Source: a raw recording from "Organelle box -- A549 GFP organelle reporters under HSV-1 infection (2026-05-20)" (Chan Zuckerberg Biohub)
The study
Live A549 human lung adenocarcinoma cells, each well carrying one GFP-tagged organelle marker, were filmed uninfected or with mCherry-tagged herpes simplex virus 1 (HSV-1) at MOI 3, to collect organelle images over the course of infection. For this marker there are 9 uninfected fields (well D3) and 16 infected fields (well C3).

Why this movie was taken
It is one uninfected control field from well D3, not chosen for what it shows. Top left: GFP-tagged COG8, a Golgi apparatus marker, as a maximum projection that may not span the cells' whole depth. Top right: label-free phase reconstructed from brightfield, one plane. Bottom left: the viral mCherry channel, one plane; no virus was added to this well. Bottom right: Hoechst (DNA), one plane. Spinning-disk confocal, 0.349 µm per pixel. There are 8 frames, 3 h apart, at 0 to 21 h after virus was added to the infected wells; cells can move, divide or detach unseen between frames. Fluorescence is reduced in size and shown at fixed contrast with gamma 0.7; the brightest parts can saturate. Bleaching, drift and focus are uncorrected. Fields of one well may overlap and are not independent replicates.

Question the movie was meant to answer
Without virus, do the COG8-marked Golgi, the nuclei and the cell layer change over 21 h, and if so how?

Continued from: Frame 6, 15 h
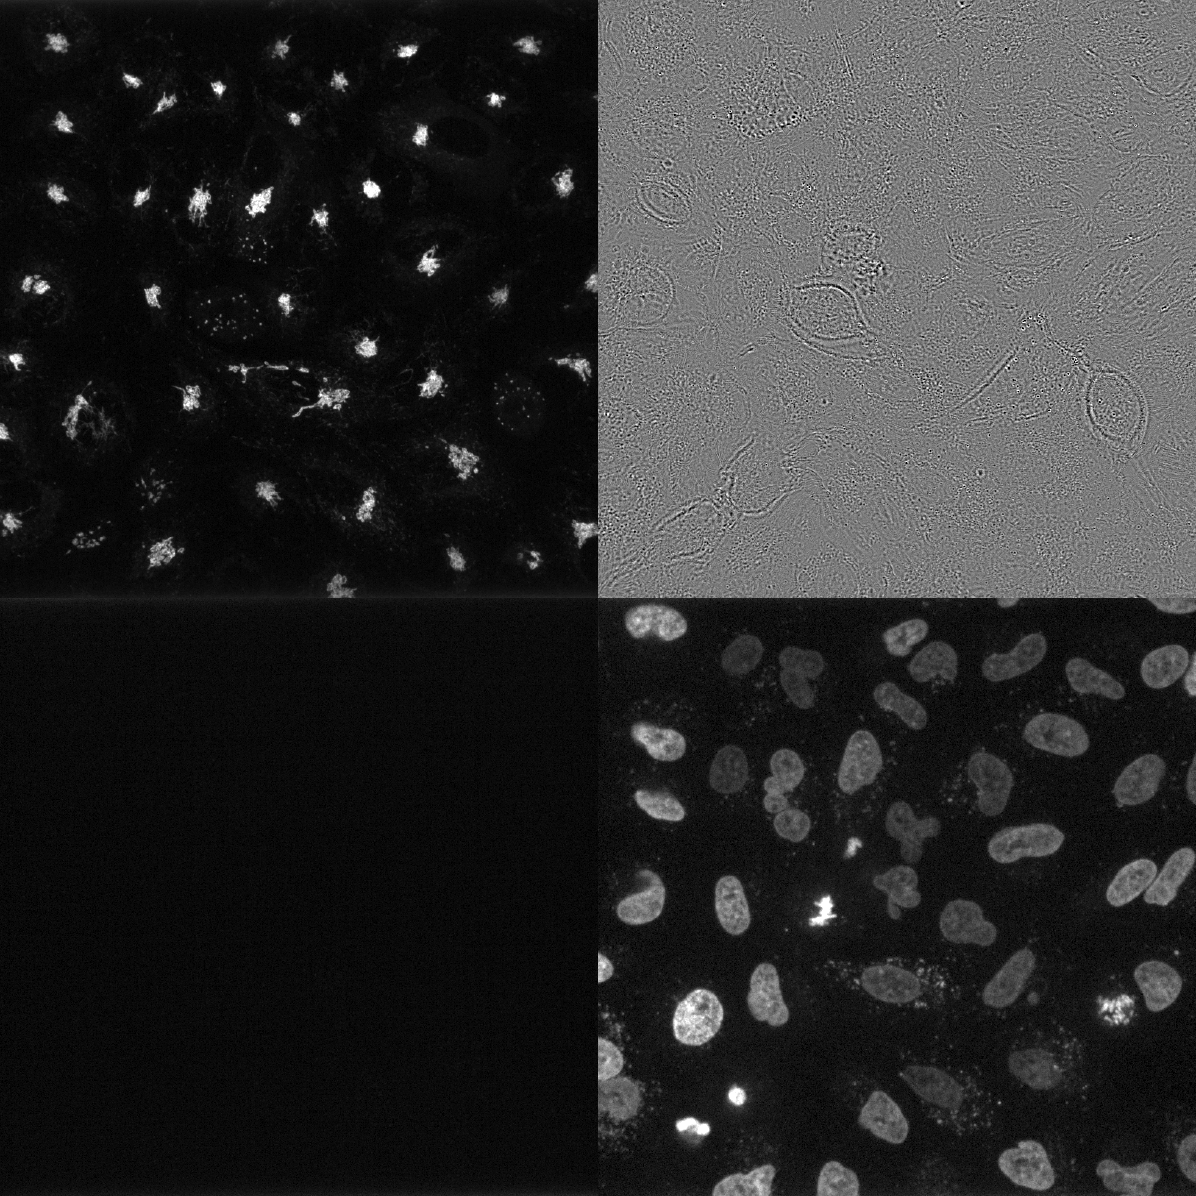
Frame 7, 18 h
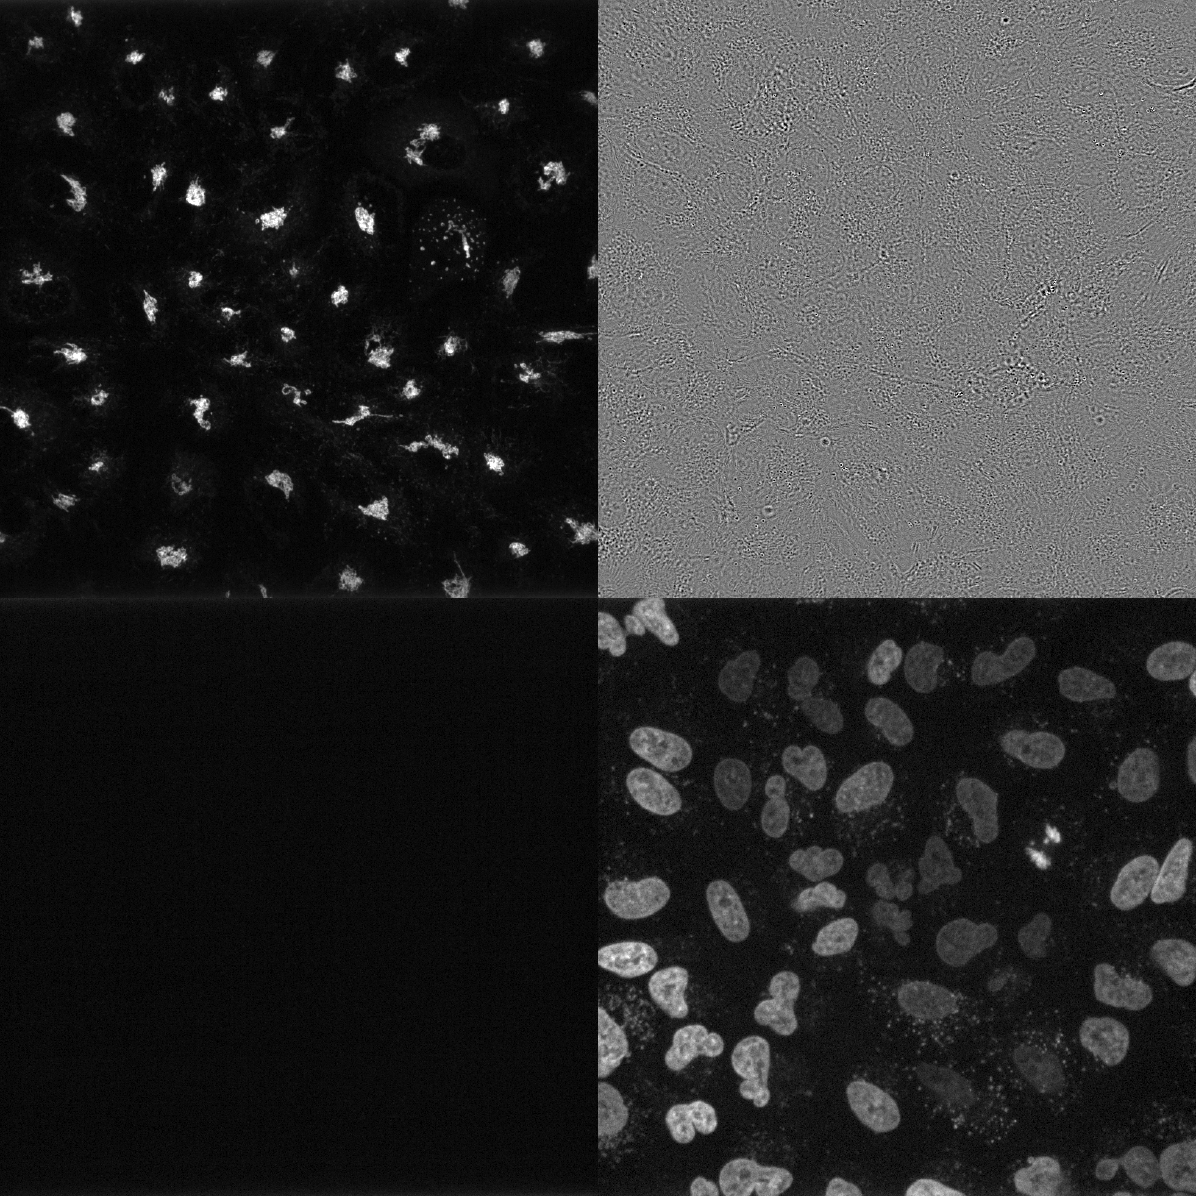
Fewer cells are caught in mitosis than at 15 h, and most of the Golgi it dispersed have regathered. Compact or short-ribbon COG8 masses again lie beside nearly every nucleus. Where the prometaphase cell lay there are now two nuclei with compact Golgi, and the coarsely textured cell at the lower left has probably divided as well, which supports the prophase reading. The irregular metaphase cell, its blebby neighbour and the two lobed daughters beside them have given way to six interphase nuclei with no corpse. That is the number expected if both cells divided, so the neighbour was more likely mitotic than dying, though movement from nearby could alter the count.

One cell, in interphase at 15 h, has reached anaphase. Two ragged chromatin plates are separating with faint material between them, possibly a lagging chromosome, and its COG8 is scattered puncta plus one rod-like remnant, so dispersal need not be complete. Just above it, two cells with uncondensed nuclei have COG8 opened into loose loops, so Golgi can also loosen without visible mitosis; late G2 is one possible reason.

Several new nuclei, including the likely daughters of the telophase cell, are deeply lobed or budded, suggesting uneven segregation or nuclear reassembly. mCherry remains absent, so these shapes also belong to the baseline.

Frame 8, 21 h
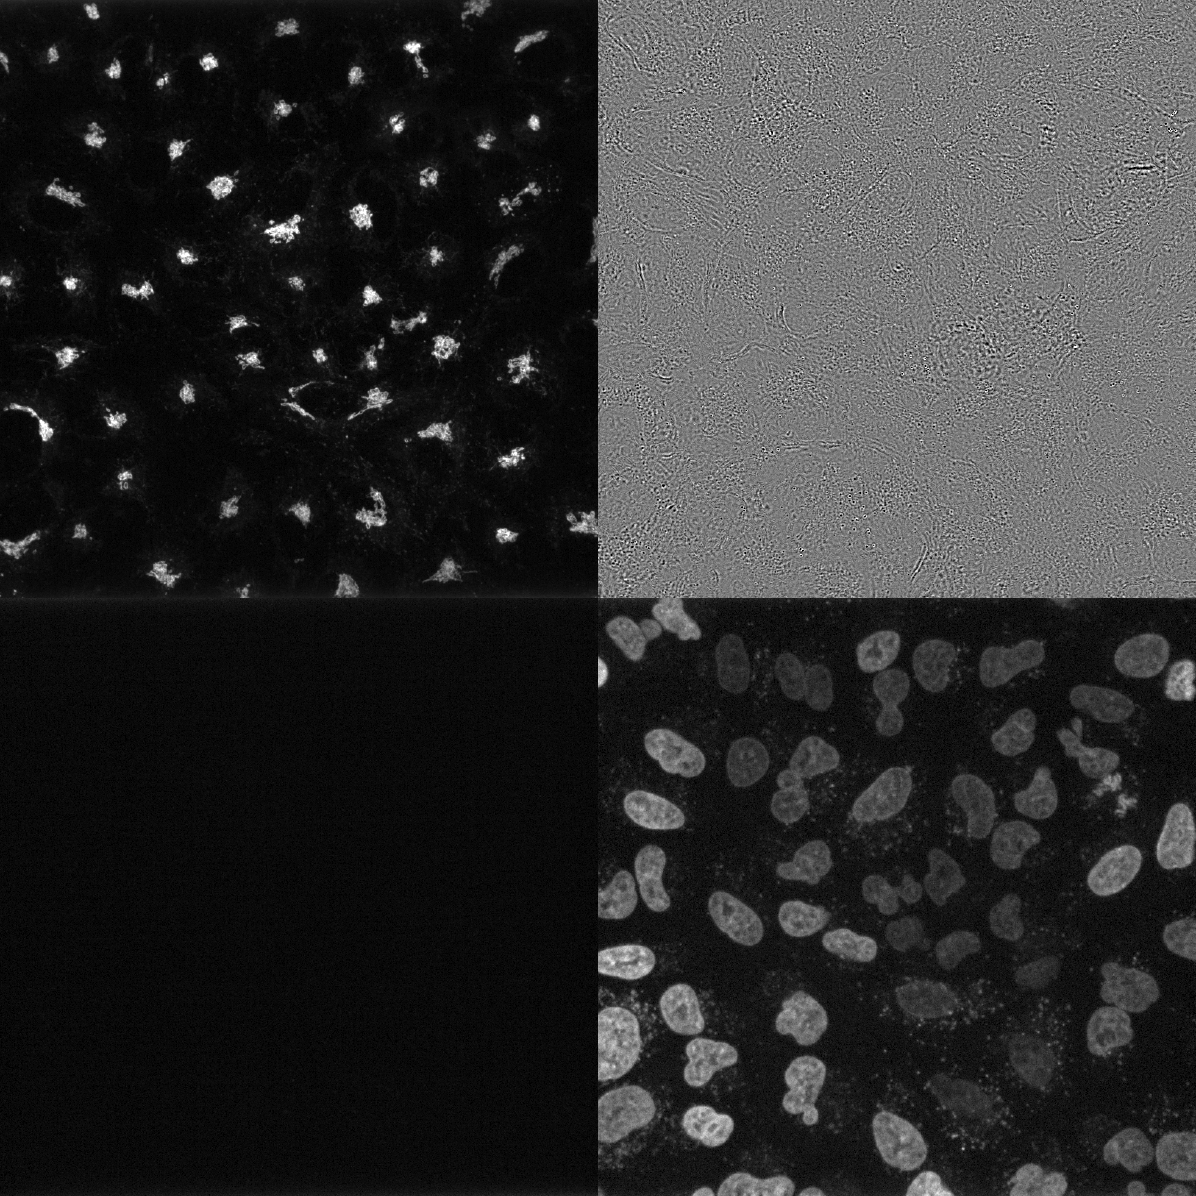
By 21 h nearly every cell has regathered its Golgi beside the nucleus; small separate COG8 pieces hold only about 1% of the thresholded signal, as at the start, after a peak near 3% at 15 h. The anaphase cell has probably become two indented interphase nuclei with compact COG8 on their far sides, again placing recovery within 3 h.

Nuclear shape stays labile. Several lobed nuclei at the lower left have rounded up, while others keep buds. One oval nucleus near the top is now a dumbbell with one COG8 mass at its waist, so interphase deformation by centrosome-linked forces is a plausible guess, though an unseen division is possible.

On the right one cell still has broken Golgi: ragged, thread-like Hoechst lumps surround several COG8 pieces with faint puncta nearby, beside a branched nucleus that keeps its own compact COG8. At 18 h the two cells with loosened Golgi lay here, so one may have divided and the other may now be in mitosis, partly out of the Hoechst plane. Failed segregation or nuclear breakdown would also fit, and the lineage is unclear.

Without virus or visible mCherry, then, the sheet closed and crowded, and Golgi remodelled in interphase and dispersed reversibly around mitosis. Lasting, widespread dispersal in non-mitotic cells would depart from this baseline; isolated dispersal or misshapen nuclei would not.

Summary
These uninfected A549 cells form a spreading, dividing epithelial sheet in which each interphase cell generally keeps its Golgi beside the nucleus. Microtubules are known to gather Golgi stacks there near the centrosome, and mitosis temporarily unlinks and disperses them (PMC9263219). From 0 to 9 h the cells spread and crawled into open substrate, which shrank from about 18% to 1% of the field, and by 12 h they had closed it. Interphase Golgi bent, branched and loosened while remaining near the nucleus. Probable daughters appeared from 6 h and a prophase cell at 9 h. At 12 and 15 h, metaphase and prometaphase cells carried COG8 as haze or scattered puncta, while a late anaphase or telophase cell at 15 h had clusters outside each chromatin mass. An anaphase cell at 18 h still had dispersed COG8. By 21 h visible nuclei had risen from about 35 to about 60 (lobes blur the count), probably through division plus some movement into the field. Nearly all cells had perinuclear Golgi, but many nuclei were lobed.

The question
Yes, all three change without virus. The sheet closes and crowds (0, 6, 12 and 21 h), nuclei multiply and often become lobed or budded (12 to 21 h), and Golgi remodel in interphase and disperse in mitosis (9 to 18 h). Dispersal does not accumulate: small separate pieces hold 1 to 3% of the thresholded COG8 signal throughout, most at 15 h and about 1% at 21 h. Two other control fields of this well likewise close, roughly double their nuclei and stay below 4%, whereas in one infected field the share reaches about 65 to 70% from 15 h. The movie answers clearly for the sheet and for the presence of mitotic dispersal. It answers partly for recovery time and nuclear shape, because 3 h gaps hide lineages and nuclei are seen in one plane. One field cannot give rates, and fields of one well are not independent replicates. No viral mCherry is evident.

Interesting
1. Lobed or clustered nuclei often follow probable divisions, including a multinucleate cell at 12 to 15 h, and mean nuclear outlines grow less smooth in all three control fields. This could reflect missegregation, faulty nuclear reassembly, or Hoechst and light damage; Hoechst dyes are reported to be phototoxic in time-lapse work (PMC10509460). I am moderately sure of the association, not the cause. Test: film H2B and lamin every few minutes, with and without Hoechst.

2. Hoechst puncta gather around COG8 in some cells, including likely daughters of the large marginal cell. Detected puncta rose about threefold by 21 h while the typical nucleus lost about a third of its Hoechst signal, with the same directions in two other control fields; more cells explain part of the rise. Lysosomal trapping is possible, and bleaching or dilution by division could dim nuclei. Dye efflux alone is a poor explanation, because some cells with very bright nuclei in other fields have dense puncta. The pattern is fairly clear, the mechanism a guess. Test: label LAMP1 and TFAM, and inhibit ABCG2.

3. One apparently undivided cell changed its Golgi from arc to near-ring and later held COG8 at both ends of its nucleus (15 to 21 h). An overlapping neighbour confuses the strands at 9 and 12 h. It may have separated or extra centrosomes, or altered microtubules. Its identity is probable, the cause unknown. Test: image centrin, tubulin and a cell-cycle reporter together.

